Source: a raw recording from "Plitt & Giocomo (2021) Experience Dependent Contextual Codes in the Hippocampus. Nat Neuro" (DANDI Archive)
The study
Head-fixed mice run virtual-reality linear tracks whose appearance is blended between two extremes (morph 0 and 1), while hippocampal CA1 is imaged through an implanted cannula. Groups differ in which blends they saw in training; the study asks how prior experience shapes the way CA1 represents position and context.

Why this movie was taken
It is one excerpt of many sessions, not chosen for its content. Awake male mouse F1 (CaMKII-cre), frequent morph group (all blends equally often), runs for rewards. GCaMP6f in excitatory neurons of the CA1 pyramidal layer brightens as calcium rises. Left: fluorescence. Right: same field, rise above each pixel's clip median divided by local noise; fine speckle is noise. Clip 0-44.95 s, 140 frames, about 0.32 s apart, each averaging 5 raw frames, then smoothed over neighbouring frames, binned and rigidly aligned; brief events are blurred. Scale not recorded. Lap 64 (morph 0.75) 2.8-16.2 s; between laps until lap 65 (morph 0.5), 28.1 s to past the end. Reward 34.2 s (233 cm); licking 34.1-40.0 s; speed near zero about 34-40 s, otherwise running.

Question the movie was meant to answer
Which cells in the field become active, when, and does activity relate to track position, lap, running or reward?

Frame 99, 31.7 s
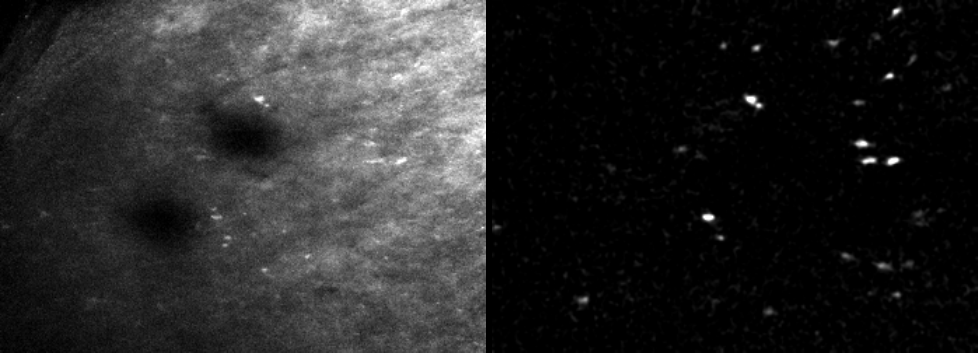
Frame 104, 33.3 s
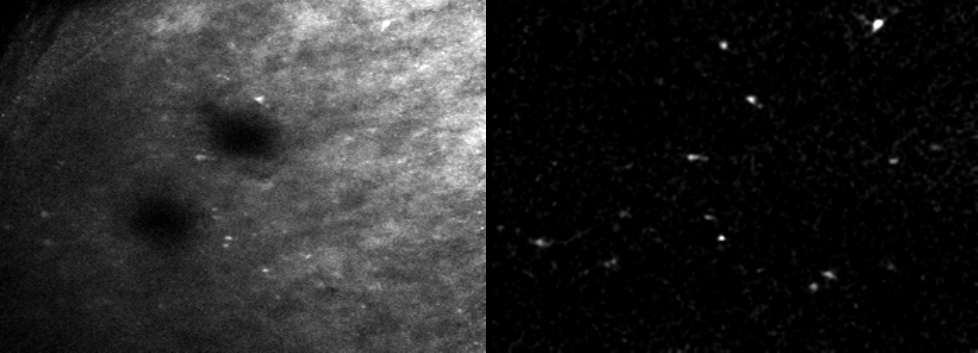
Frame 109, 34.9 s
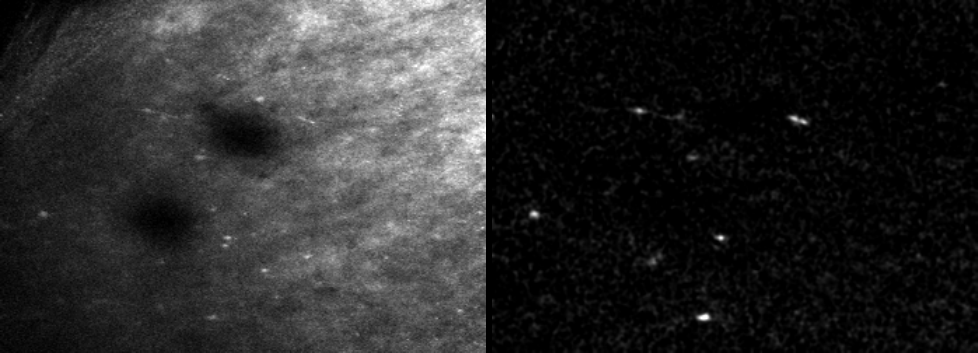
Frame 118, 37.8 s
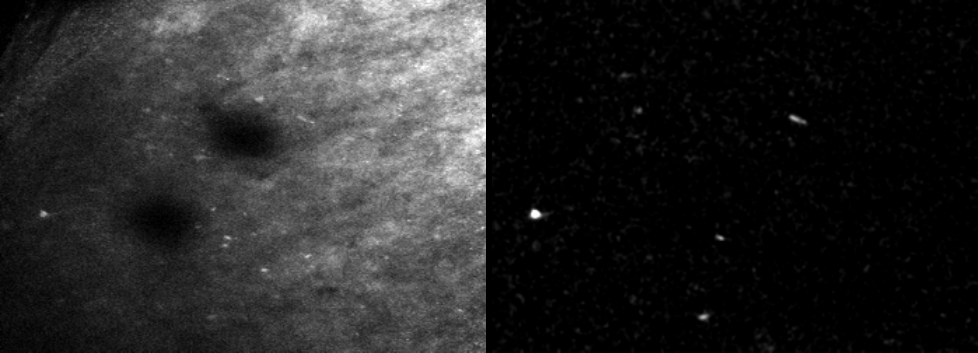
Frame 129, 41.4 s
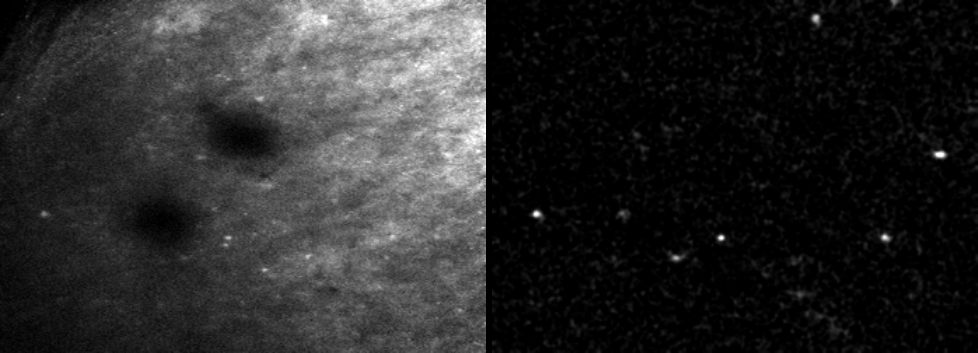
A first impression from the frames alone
Cells active during reward and immobility lie almost entirely on the dark-patch side, while the far side goes silent until running resumes. Seen: from 34.6 to 39.8 s every clear signal (outlying cell, two-process cell, elongated cell, far-below cell, small spot, and the three signals at 38.5 s) lies near or on the side of the dark patches. The far third shows at most a faint spot. While the mouse runs, that third supplies many of the strongest cells (0.0, 6.8 to 7.4, 17.8 and 31.7 s), and two far cells are among the first back on at 40.7 to 41.1 s. Inference: running-active and rest- or reward-active cells may segregate across the field. If the plane cuts the layer obliquely, this axis could correspond to CA1 depth, where other work reports state-dependent differences between sublayers. The notes describe turnover but not this spatial split. There are few cells and one stop, so chance is a real alternative.

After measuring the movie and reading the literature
Bright side goes quiet when mouse stops
At two stops by one mouse, filmed in the same patch of hippocampus, almost none of the active cells lay on the bright side (0 of 14 and 0 of 9 signals), but stops by two other mice showed no such bias and the cause is unknown.

What could not be tested comes first: each F1 excerpt holds one stop, there is no depth stack, and the source paper could not be opened.

When mouse F1 stopped for reward, the bright third of the imaged CA1 field fell nearly silent. After cells were merged with their processes, 0 of 14 active signals lay there (5 dim side, 9 middle; p=0.0007). Equal-length running windows held at least 2 far ROIs, median 10. A separate detection with background removed found 0-1 far blobs against running medians of 8-12; focus and brightness did not change enough to explain this. Brief far-side silences do also occur while running.

A second movie of the same field contains one full stop, and it shows the same bias: 0 of 9 far, 7 dim side (mean x p=0.0001; far count p=0.025, or 0.09 for signals starting in the stop). In shared coordinates one decaying ROI counts as far. Shuffling whole blocks of neighbouring cells leaves p=0.006 and 0.0003. Other mice do not show it: F5 had 5 of 23 far signals and R4 5 of 18, near their overall shares, and F2's slow period shifts the other way. Axes cannot be matched between mice.

Are these resting cells? At threshold 45, 6 of 13 main-stop ROIs and 7 of 9 second-stop ROIs also fired in running, so exclusivity is not supported; but 7 of 13 did not, so a preference for stopping remains possible. The two stops shared 3 ROIs at that threshold and 1 at a stricter one.

Place coding, my first explanation, does not hold for the main stop. On three running passes through the same position, 0, 0 and 1 of its 13 ROIs fired, and on the first pass 6 of 9 active ROIs were far-side. It gets some support for the second stop: 3 of 9 ROIs fired on the main movie's pass through that place (p=0.009), but only 1 of 9 on the pass in its own movie.

I therefore put sparse sampling of a reduced active population at about 45%, a true regional or depth gradient at 35% and place or approach coding at 15%. What is seen is a one-sided bias at two stops in one field. The cause is untested. The closest work, from the same laboratory, found no reliable anatomical bias of reward-relative cells (PMC12229899); cells modulated in immobility were intermingled in depth (PMC13400744). The decisive test is every stop in both F1 sessions with shuffled positions, plus a depth stack.

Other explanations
1) A real regional or depth gradient in stop- or reward-related recruitment in this field: about 35%. For: same side at 2 of 2 F1 stops with mostly different cells, survives block shuffles. Against: 0 of 2 stops in other mice along image x; mean x not significantly related to speed in F1 running bins (rho 0.09, 0.27); no z-stack; related published tests found no depth bias. 2) Place or reward-approach cells: about 15%. For: 3 of 9 second-stop ROIs (stop at 297 cm) fired in the main movie on the running pass through 270-330 cm (0.48 expected, p=0.009; 0.017 given side); with ROIs as cells this may be fewer, because some are processes of one cell. Against: 1 of 9 on the same-position running pass in their own movie (p=0.38); for the main stop at 231 cm, 0 of 13, 0 of 13 and 1 of 13 on three running passes (p=1, 1, 0.41), and 6 of 9 ROIs active on the main-movie pass at that position were far-side, so position alone does not silence the far side. Morphs differ between laps, which could hide place cells. 3) Focus, motion, brightness or display processing: about 3%. 4) A separate immobility-only class confined to the dark side: about 2%; 9 of 14 main-stop signals are mid-field and many stop ROIs also fire in running.

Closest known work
Nearest: PMC12229899 (passages opened; Sosa, Plitt & Giocomo), same laboratory, head-fixed VR, two-photon CA1: no reliable medio-lateral, antero-posterior or superficial-deep bias of reward-relative or track-relative cells. It tests reward-referenced tuning, not who is active at the stop. PMC13400744 (passages opened): place cells keep coding in awake immobility; modulated and unmodulated cells intermingled along depth; electrophysiology. PMC12933062 (passages opened): no topography or clustering of place cells; reward-related clustering and clustering on linear tracks not excluded. PMC5321734 (passages opened): deep and superficial cells differ in landmark tuning. PMC13630386 (passages opened): introduction reviews sublayer differences, including deep-cell reward responses; its own subject is sleep ripples. Left as new: only a one-sided bias of active cells at two stops in one field of one mouse.

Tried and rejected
Focus, motion, saturation and background dip: rejected as causes. Counting processes as cells: bias survives merging. Local clustering: survives a block shuffle. Place coding as the main explanation, which I first favoured: rejected for the main stop after comparing running passes. Speed gradient in F1 outside the stop: not significant. Fixed stop ensemble: 3 shared ROIs at threshold 45, 1 at 60. Other mice: no dark-side bias.
Raw-data handling: measurements use the 8-bit display movie, not raw frames. Averaging 5 frames and smoothing can hide brief events, and the median baseline hides cells active most of the clip; both act equally in stop and running, so they should not create a change in time (inference). Excerpting is the real weakness: each F1 clip is about 45 s of a session of over 30 minutes and holds one stop.

